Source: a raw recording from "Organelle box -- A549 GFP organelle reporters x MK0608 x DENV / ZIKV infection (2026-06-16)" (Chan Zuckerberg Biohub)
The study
Live A549 human lung adenocarcinoma cells carrying one GFP organelle marker and one mCherry virus reporter are filmed with or without dengue or Zika virus, and with MK-0608 (an inhibitor of viral genome replication) or its solvent DMSO.

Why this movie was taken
It is one of 9 fields of the uninfected, DMSO-treated condition, the control for wells with Zika virus and/or 30 µM MK-0608. Nobody chose it for what it shows. Top left: GFP-SEC61B (endoplasmic reticulum), maximum projection that may not span the whole cell depth. Top right: label-free phase, one plane. Bottom left: mCherry pAL17, a Zika translocation sensor; from general knowledge, not the record, such sensors are anchored in the endoplasmic reticulum and enter the nucleus once cut by viral protease. Bottom right: merge, GFP green, mCherry magenta. Spinning-disk confocal, 0.353 µm per pixel; four frames at 0, 6, 12 and 18 h after the first. Cells can move, divide or detach unseen between frames. Contrast is fixed, gamma 0.7; bright parts can saturate. Bleaching, drift and focus are uncorrected.

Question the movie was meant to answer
Without virus or antiviral, how do the cells, the SEC61B marker and the sensor look, and does anything change over 18 h?

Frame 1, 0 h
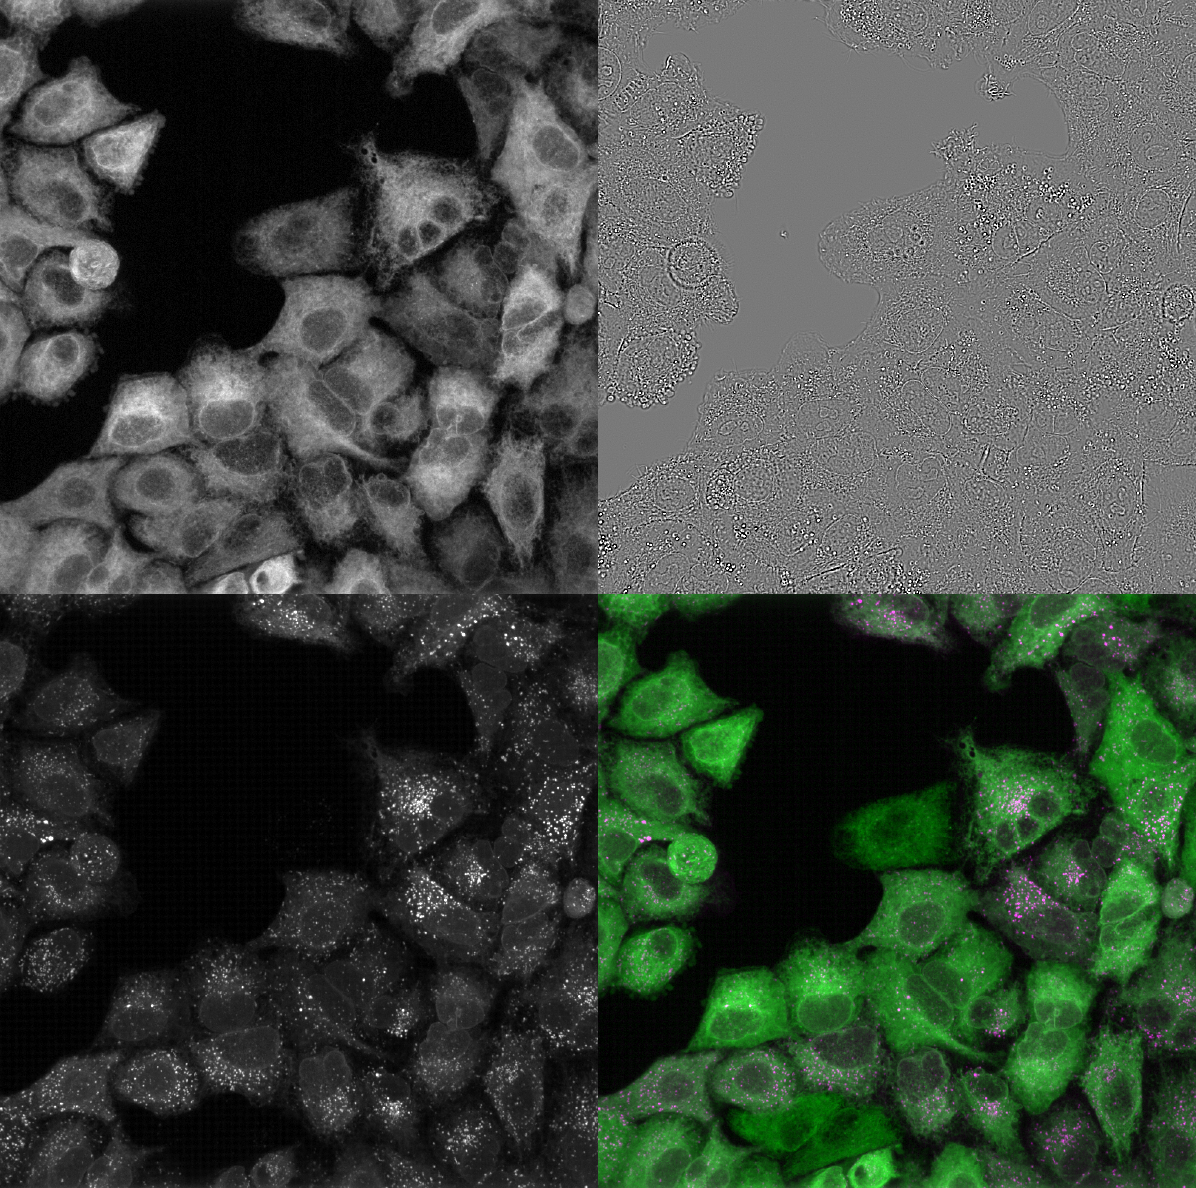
These A549 lung carcinoma cells carry two reporters of the endoplasmic reticulum (ER), the membrane system that flaviviruses remodel into replication sites. SEC61B is a small subunit of the channel that passes new proteins into the ER, so its GFP tag marks a membrane continuous from the nuclear envelope to the cell periphery. The pAL17 sensor should stay on that membrane until a viral protease cuts it and frees mCherry to enter the nucleus. With no virus and only solvent, this field tests whether ER shape and sensor location hold steady for 18 h on their own.

The cells now form a patchy epithelial sheet that leaves about a quarter of the substrate open. SEC61B fills their cytoplasm, is finely reticular in thin margins, and rims the nuclei. The sensor shows a faint ER-like haze with nuclear rims, and nuclei are about as bright as the cytoplasm around them, as expected without protease. Many cells also hold bright sensor puncta, often clustered beside the nucleus, probably lysosomes, where mCherry resists acid quenching (PMC3931630), although aggregates are possible. A SEC61B-positive cell at the gap edge has almost no sensor and only a few very faint specks, and two cells lower in the sheet are equally sensor-poor; this argues against autofluorescence as the main source and shows that expression is uneven. The edge cell's neighbour is multinucleate, with a short ruffled protrusion toward the gap and most of its puncta on that side of its nuclei. A few cells are rounded, either dividing or detaching.

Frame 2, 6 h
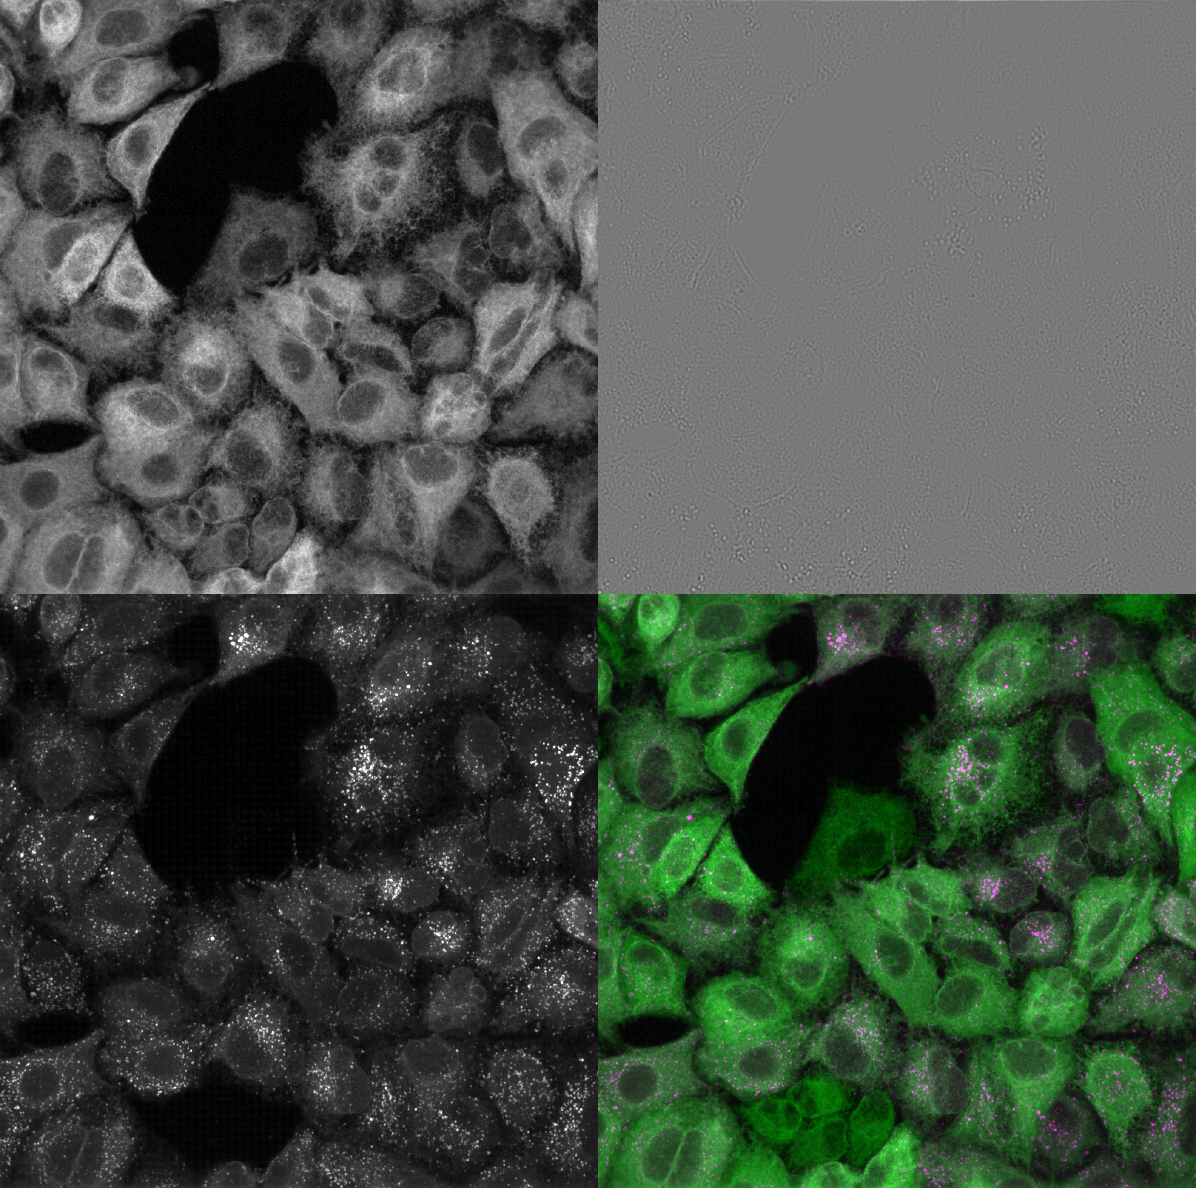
The epithelial sheet is closing over its bare substrate: cells from both sides have advanced and spread, so open area has fallen from about a quarter of the field to about 8%, leaving one large, shrunken gap and a few small ones. They probably crawl in on actin-driven protrusions, with division adding cells. Near the bottom, the two sensor-poor cells have apparently become a cluster of about four smaller ones, also sensor-poor, so low expression is probably inherited. The rounded cell on the left is gone; two compact, SEC61B-bright cells nearby could be its daughters, but division fell between frames.

Through this movement, SEC61B still forms nuclear rims and peripheral networks. The sensor still fills no nucleus, consistent with no protease cleavage. Its puncta persist beside nuclei and keep about the same average size across the field; a cell toward the right with especially coarse puncta already had them at 0 h, so this is a standing difference between cells. The multinucleate cell, now clearly trinucleate, meets the gap with a broad margin and still holds about three quarters of its punctate signal on that side. One compact cell holds several small nucleus-like compartments, perhaps after faulty mitosis. Phase has lost focus, so its fading contrast says nothing about cell health.

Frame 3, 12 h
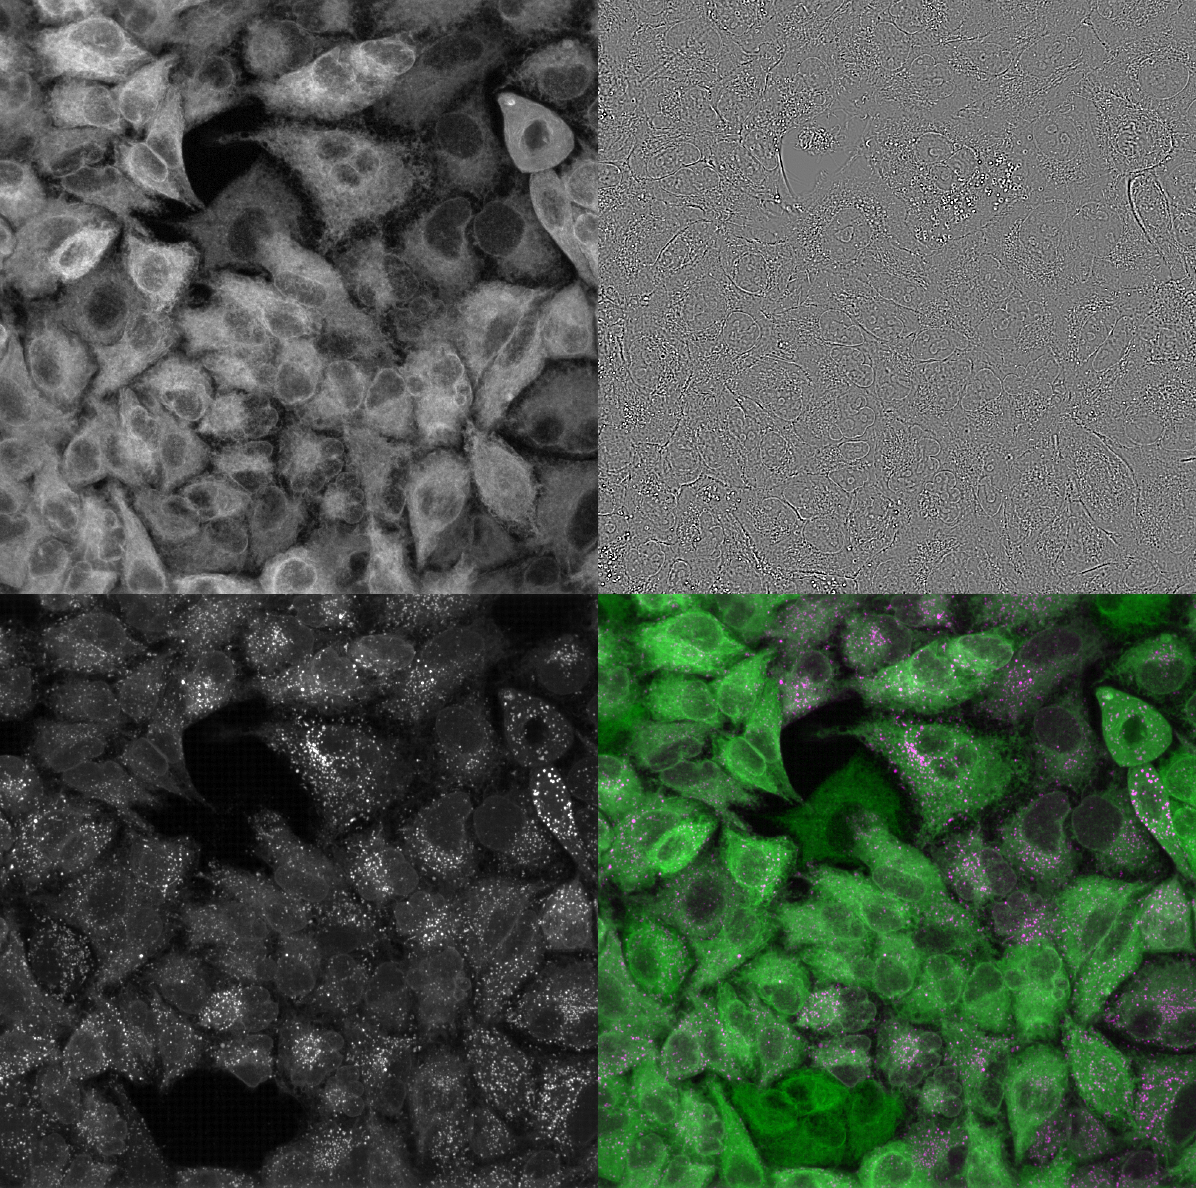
The sheet has nearly sealed, with only 2-3% of the field still open: the left-hand gap has closed and only a remnant of the large one remains. The trinucleate cell has sent a pointed protrusion into it, and the sensor-poor edge cell still spans its lower side. Cells are more tightly packed, especially lower in the sheet, probably through division and crowding. The trinucleate cell's sensor puncta still lie mostly on the gap-facing side of its nuclei, as they have since 0 h, perhaps because lysosomes gather near a centrosome oriented toward the front.

One division has now been caught in progress. At the right, a smooth-edged, teardrop-shaped cell has lost its nuclear rim; SEC61B is spread evenly through its cytoplasm but leaves a sharp central clearing that also excludes the sensor, and phase shows streaky, condensed chromosomes there. The cell is probably in prometaphase or metaphase, when ER is known to be kept out of the spindle zone (PMC10336565).

Elsewhere the sensor still outshines the cytoplasm in no nucleus, and SEC61B still forms rims and networks. The bottom cluster remains about four sensor-poor cells, supporting inherited low expression. The compact cell with several nuclear compartments has survived and spread, arguing against apoptotic fragmentation. Phase detail has returned, confirming the earlier loss was focus.

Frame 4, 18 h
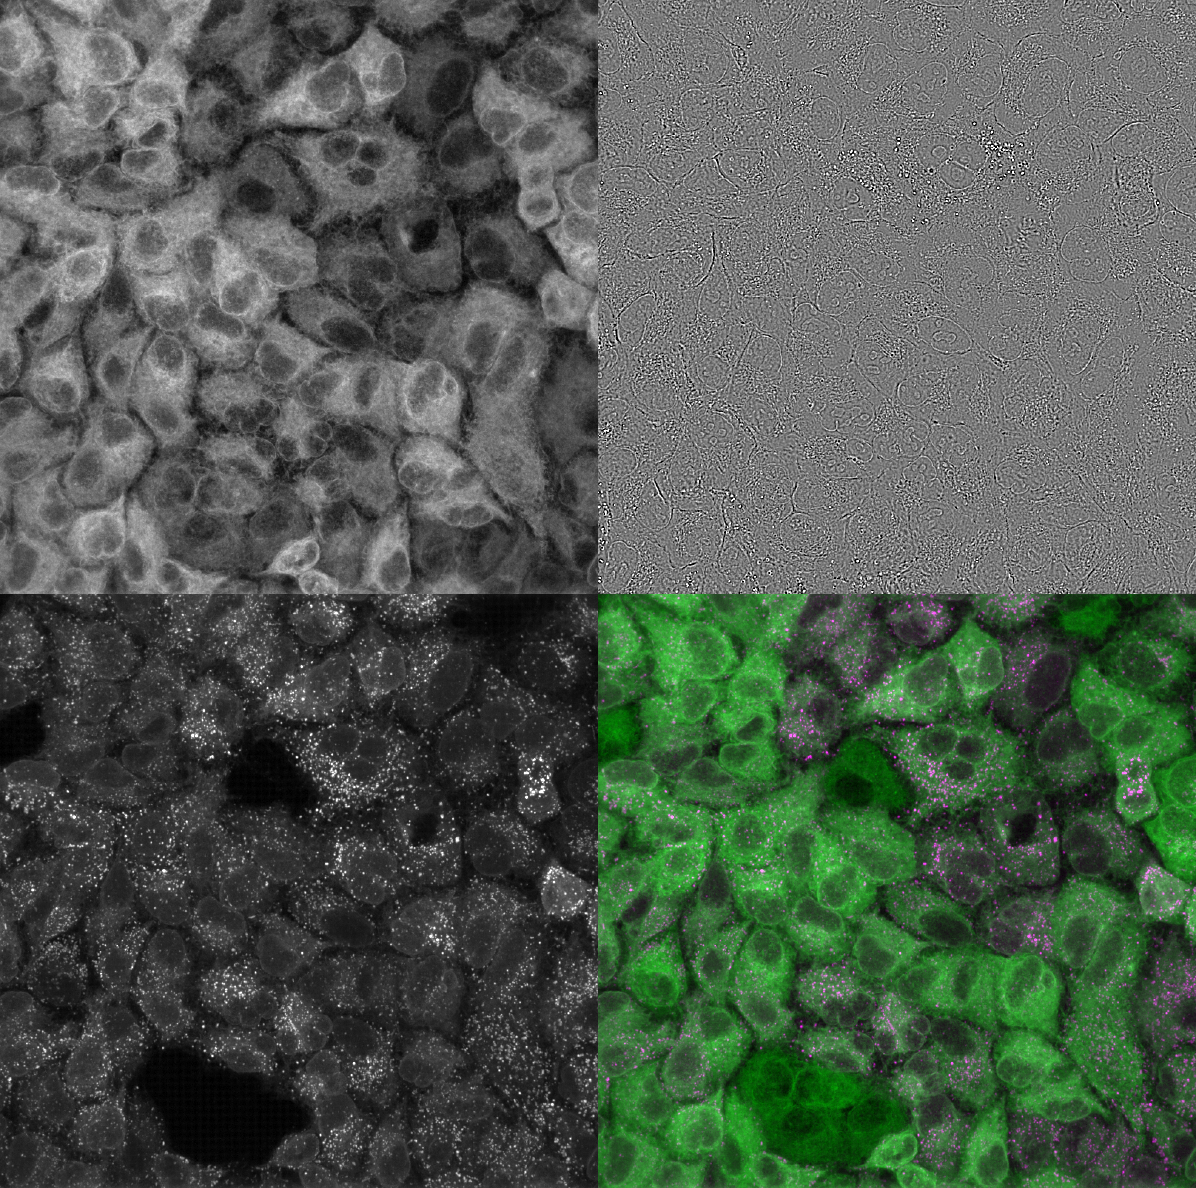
The sheet has now sealed: neighbours cover the last open substrate, and the sensor-poor edge cell, once spread along the gap, is compact and enclosed. The trinucleate cell has lost its pointed protrusion, and its sensor puncta now spread around and below its nuclei, ending a bias toward the gap that had held since 0 h. Losing the free edge probably ended its front-rear polarity, though one cell cannot establish this.

Division continues in the crowded sheet. At the right, two SEC61B-bright cells now lie where the mitotic teardrop-shaped cell was, probably its daughters. The coarse-puncta cell beside them has become two small, smooth lobes, each with its own nucleus-like clearing, possibly a new daughter pair. Below the trinucleate cell, a cell that had an intact kidney-shaped nucleus at 12 h now has a sharp clearing lacking both markers, no nuclear rim, and streaky chromosome-like texture in phase, so it has probably entered mitosis.

The sensor still fills no nucleus selectively, and SEC61B still forms rims and networks in interphase cells. The sensor has nevertheless brightened: where SEC61B is equally bright, its haze is about 17% above 0 h, and puncta are more numerous per covered area, probably through continued synthesis and build-up. The bottom cluster remains sensor-poor. Over 18 h, uninfected cells thus changed position, shape and crowding without visible protease-like sensor release or field-wide ER reorganization, but puncta, multinucleation and mitotic ER clearings belong to this baseline and cannot by themselves signal infection.

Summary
SEC61B marks an ER membrane running from the nuclear envelope to the cell margins, while the sensor should stay on that membrane unless a viral protease frees its mCherry. At 0 h, a patchy A549 sheet left about 26% of the field open. Cells advanced and spread, leaving 8% open by 6 h, 2-3% by 12 h and a sealed, crowded sheet by 18 h. Division added cells: two sensor-poor cells apparently became about four by 6 h, one cell was probably in mitosis at 12 h with two likely daughters in its place at 18 h, and another had probably entered mitosis at 18 h. A trinucleate cell pointed a protrusion into the last gap at 12 h and lost it once enclosed. Through this, SEC61B kept its nuclear rims and peripheral networks in interphase cells, losing the rim only in the mitotic ones. The sensor stayed an ER-like haze with bright cytoplasmic puncta, probably lysosomal, and filled no nucleus selectively, though it brightened modestly. The cells thus migrated, divided, crowded and changed shape without field-wide ER reorganization.

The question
Largely. All four frames clearly show the control appearance: reticular SEC61B with nuclear rims, sensor haze and puncta, and sampled nuclei typically about as bright as, or slightly dimmer than, their cytoplasm. The sensor does respond in this dataset: in a Zika-infected field of another well, bright nuclei sampled at 18 h were about sevenfold above their cytoplasm. Comparing 0 with 18 h clearly shows gap closure, crowding and shape change. Expression is not perfectly stable: at matched SEC61B brightness the sensor haze rose about 17% here and 12-20% in three other fields of the same well, while SEC61B inside cells stayed level. Bleaching is uncorrected and six-hour intervals could hide brief events. Nuclear-to-cytoplasmic ratio is therefore a safer readout than total sensor brightness. Sensor-poor cells could not report infection and should be excluded from scoring. Puncta, multinucleation and mitotic ER clearings belong to the baseline, and infected wells should be compared at similar cell density.

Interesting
Sensor-poor cells persist as a group. The bottom pair becomes about four cells by 6 h that stay sensor-poor to 18 h, suggesting inherited silencing or loss of the sensor gene. Persistence is clear; lineage is fairly likely. Frequent imaging, then sorting and sensor-DNA measurement, would separate these causes.

Cells with abnormal nuclei survive. The trinucleate cell persists through all four frames, and the cell with several nuclear compartments first noted at 6 h had spread by 12 h. Failed cytokinesis, fusion or faulty chromosome segregation could explain them. Survival is fairly certain, cause unknown. A DNA label and frequent imaging would test this.

Sensor puncta may follow cell polarity. In the trinucleate cell about three quarters of the punctate signal lay toward the gap at 0, 6 and 12 h, then spread around and below the nuclei at 18 h, perhaps because lysosomes reposition when a free edge disappears. Confidence is low, from one cell. Lysosome and centrosome labels, with scratch wounds in many cells, would test both puncta identity and movement.

